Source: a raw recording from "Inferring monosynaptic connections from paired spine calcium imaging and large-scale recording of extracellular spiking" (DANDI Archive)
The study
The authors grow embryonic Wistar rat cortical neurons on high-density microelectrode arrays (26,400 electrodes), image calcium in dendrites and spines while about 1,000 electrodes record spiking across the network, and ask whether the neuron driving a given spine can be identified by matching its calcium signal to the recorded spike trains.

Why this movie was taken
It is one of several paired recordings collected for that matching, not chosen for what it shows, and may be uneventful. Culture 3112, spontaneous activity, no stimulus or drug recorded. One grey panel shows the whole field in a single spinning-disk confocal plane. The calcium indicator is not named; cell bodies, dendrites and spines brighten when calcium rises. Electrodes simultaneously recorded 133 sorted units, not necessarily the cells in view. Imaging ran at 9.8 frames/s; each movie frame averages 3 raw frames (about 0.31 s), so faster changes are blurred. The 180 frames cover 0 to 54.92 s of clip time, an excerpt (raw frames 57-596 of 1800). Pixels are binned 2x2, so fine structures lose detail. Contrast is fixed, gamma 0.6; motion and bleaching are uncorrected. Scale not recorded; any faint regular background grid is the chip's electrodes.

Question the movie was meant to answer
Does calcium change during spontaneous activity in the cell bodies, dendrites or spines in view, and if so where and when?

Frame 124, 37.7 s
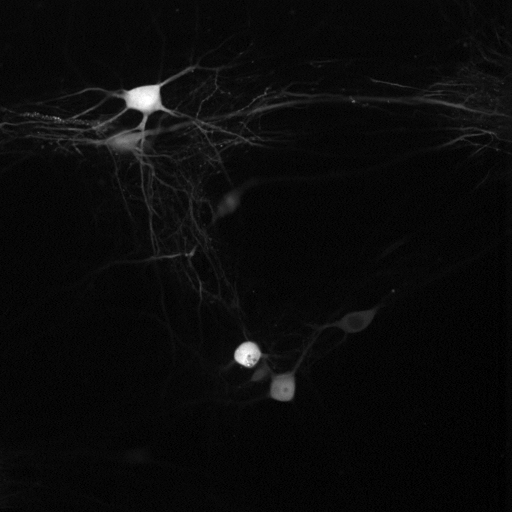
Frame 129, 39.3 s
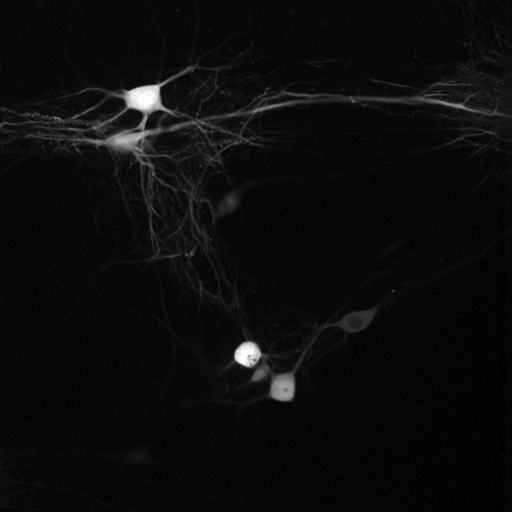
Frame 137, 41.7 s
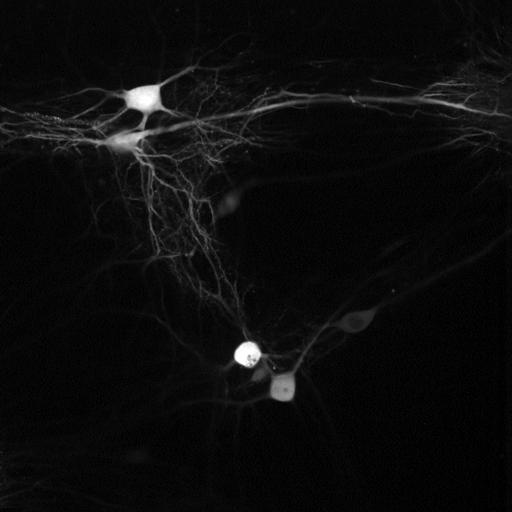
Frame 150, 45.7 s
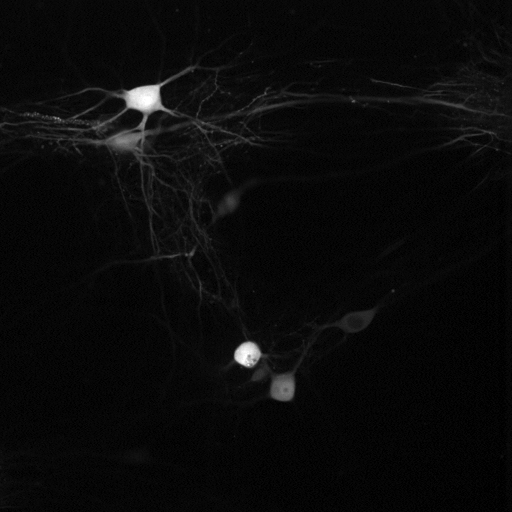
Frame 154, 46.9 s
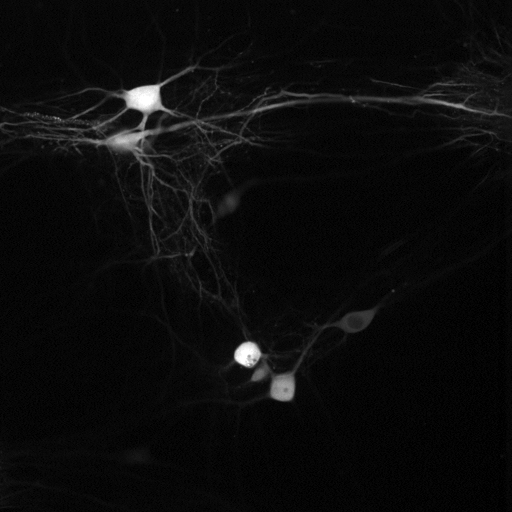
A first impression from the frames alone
The spindle neuron's response seems set by time since the network's last burst, not since its own last response. The spindle neuron responds at 38.0 s, shows no response in the partial burst at 41.7 s, and responds again at 46.0 s. By then it has had about 8 s without its own response, but the network has had only about 4.3 s. It rises nearly threefold, as it does after network rests of 4 to 5 s, not the fivefold seen after 5.5 to 6.7 s. Inference: skipping a burst did not restore it, so the slowly recovering resource probably lies in its inputs (for example depressed synapses from cells that did fire at 41.7 s) rather than in its own spike adaptation. The clip thus contains a natural test of two explanations the notes left open. It is one event, and fold change depends on the starting level.

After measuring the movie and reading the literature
Skipping one burst did not restore a neuron
One cultured rat neuron that almost sat out a small network burst did not answer the next burst any more strongly, as if the network's rest mattered more than its own, but this happened once, other cells in the field gave mixed answers, and the cause was not tested.

Tests that could not be run come first: synaptic current was not recorded, the units firing in each burst are not available here, and the other 1260 raw frames, where more skipped bursts may lie, were not supplied. The cause is therefore untested.

When a culture fires in bursts, each neuron needs time before it can answer fully again. The delay could lie in the neuron, tired by its own spikes, or in the network driving it. A neuron that sits out a burst separates the two: if its own spiking tires it, skipping should restore it.

The spindle cell offers one such case. In 11 of 11 bursts its calcium rise follows network rest in three steps: almost nothing after 3.6 s or less, 89-262 units after 4.1-4.7 s, 512-605 after 5.5 s or more. The steps survive deconvolution and other boxes on the cell; clipping, drift, frame averaging and baseline do not make them. At 41.5 s it nearly stayed silent; 'no response' is really about 9 units, 5% of the next one. At 45.9 s, almost 8 s free of its own activity, it rose 229 in a full 1536-spike burst; bursts of that size after longer network rest gave about 600. A model reset by every listed burst predicts this response; a model of own fatigue overshoots about two-fold.

Several measurements go the other way. At the same 4.4 s network rest, 14.4 s gave only 89, so skipping may have helped partly. Four cells nearly skipped 41.5 s: the spindle supports the network reading, the lower-left cell does so only if burst size is included, the small cell recovers too fast to tell, and the top cell's soma fits own fatigue better, though it is clipped and its dendrites are mixed. A resource emptied in proportion to recorded spikes fails, and a mini-event at 17.2 s reset nothing. No clean repeat was found in 5 other movies: one cell fits neither model, and two other cultures follow burst size.

So, for this cell and this event, fatigue set only by its own spiking is unlikely. Depressed inputs are one inference; lasting inhibition, a different burst composition or a mixture would serve.

That bursts and evoked responses grow with preceding silence is published for such cultures, with synaptic depression and excitability adaptation both proposed (PMC3240185; PMC3795681). I did not find the skipping-cell comparison, but the search was limited and the source paper was not read.

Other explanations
1. Chance or composition: which inputs took part, or burst shape, on top of a loose interval effect. About 25%. For: 4.1-4.7 s intervals alone give 89-262; one informative event; units in each burst not identified here. Against: 7 of 7 bursts of 1477-1642 spikes still split by interval (4 large, 3 smaller).
2. Own spike adaptation or after-hyperpolarisation only. About 13%. For: fits the rest moderately (R2 0.74; 0.81 with burst scaling); the top-cell soma fits it. Against: predicts the spindle at 45.9 s about two-fold too high. A mixture of own and network recovery is also possible, since 45.9 s exceeds 14.4 s at equal network rest.
3. Lasting inhibition of this cell evoked at 41.5 s. About 10%. Not excluded; no drug and no cell type recorded.
4. Optical or display artefact. Under 2% for the spindle: ring rises about 4 units when the soma rises 186, no clipping. It does affect the top cell's soma.

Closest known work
Nearest: PMC3240185 (opened in full, abstract-length). Rat cortical cultures on electrode arrays: the preceding interval best predicted network-burst length; evoked response length saturated exponentially with prior inactivity; short-term synaptic depression and activity-dependent adaptation of excitability both proposed. Same: recovery with network silence. Left as new: one imaged cell that skips a burst, used to separate own from network history; one event.
PMC3795681 (opened, passages): cultures with GABA-A blocked plus model; depression, facilitation and slower cellular adaptation (2-8 s). Same two candidate fatigue mechanisms; differs in separating them by interval statistics and modelling.
PMC5665536 and PMC4505148 (search abstracts only): synaptic-plasticity model of bursts; evoked responses against ongoing activity.

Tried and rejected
Saturation, drift, repeated frames: none for the spindle; top-cell soma is clipped (22% of box in the median frame, 55% at worst). Averaging: 3-frame averaging blurs peaks by up to 0.31 s, but summed deconvolved signal keeps the steps (0.92, 0.47, 0.13, 1.09, 0.02, 0, 0.84, 0.37, 0.02, 0.38, 0.99). Single plane: not a projection; neurites crossing nearby could supply the tiny 41.7 s rise, not the steps. Excerpt: only 540 of 1800 raw frames are here, so one skipped burst is all that could be tested; more may exist outside it.
Burst size alone: rejected for the spindle (1536 and 1615 spikes gave 229 and 222; 1539 and 1545 gave 605 and 592).
rec_15975310, upper-left cell: skipped 23.0 s (0.00), then 0.40 at 25.3 s. Network model predicts 0.00-0.10, or 0.04-0.31 scaled; own model 0.71-0.99, or 0.53-0.62 scaled. Neither fits; the burst was small (1003 spikes) and the cell tracks burst size (958 spikes, 3.7 s: 0.17; 1515 spikes, 3.9 s: 0.98). Not counted.
Other cultures: rank correlation with network interval -0.30 to 0.19, with spike count 0.44 to 0.88.

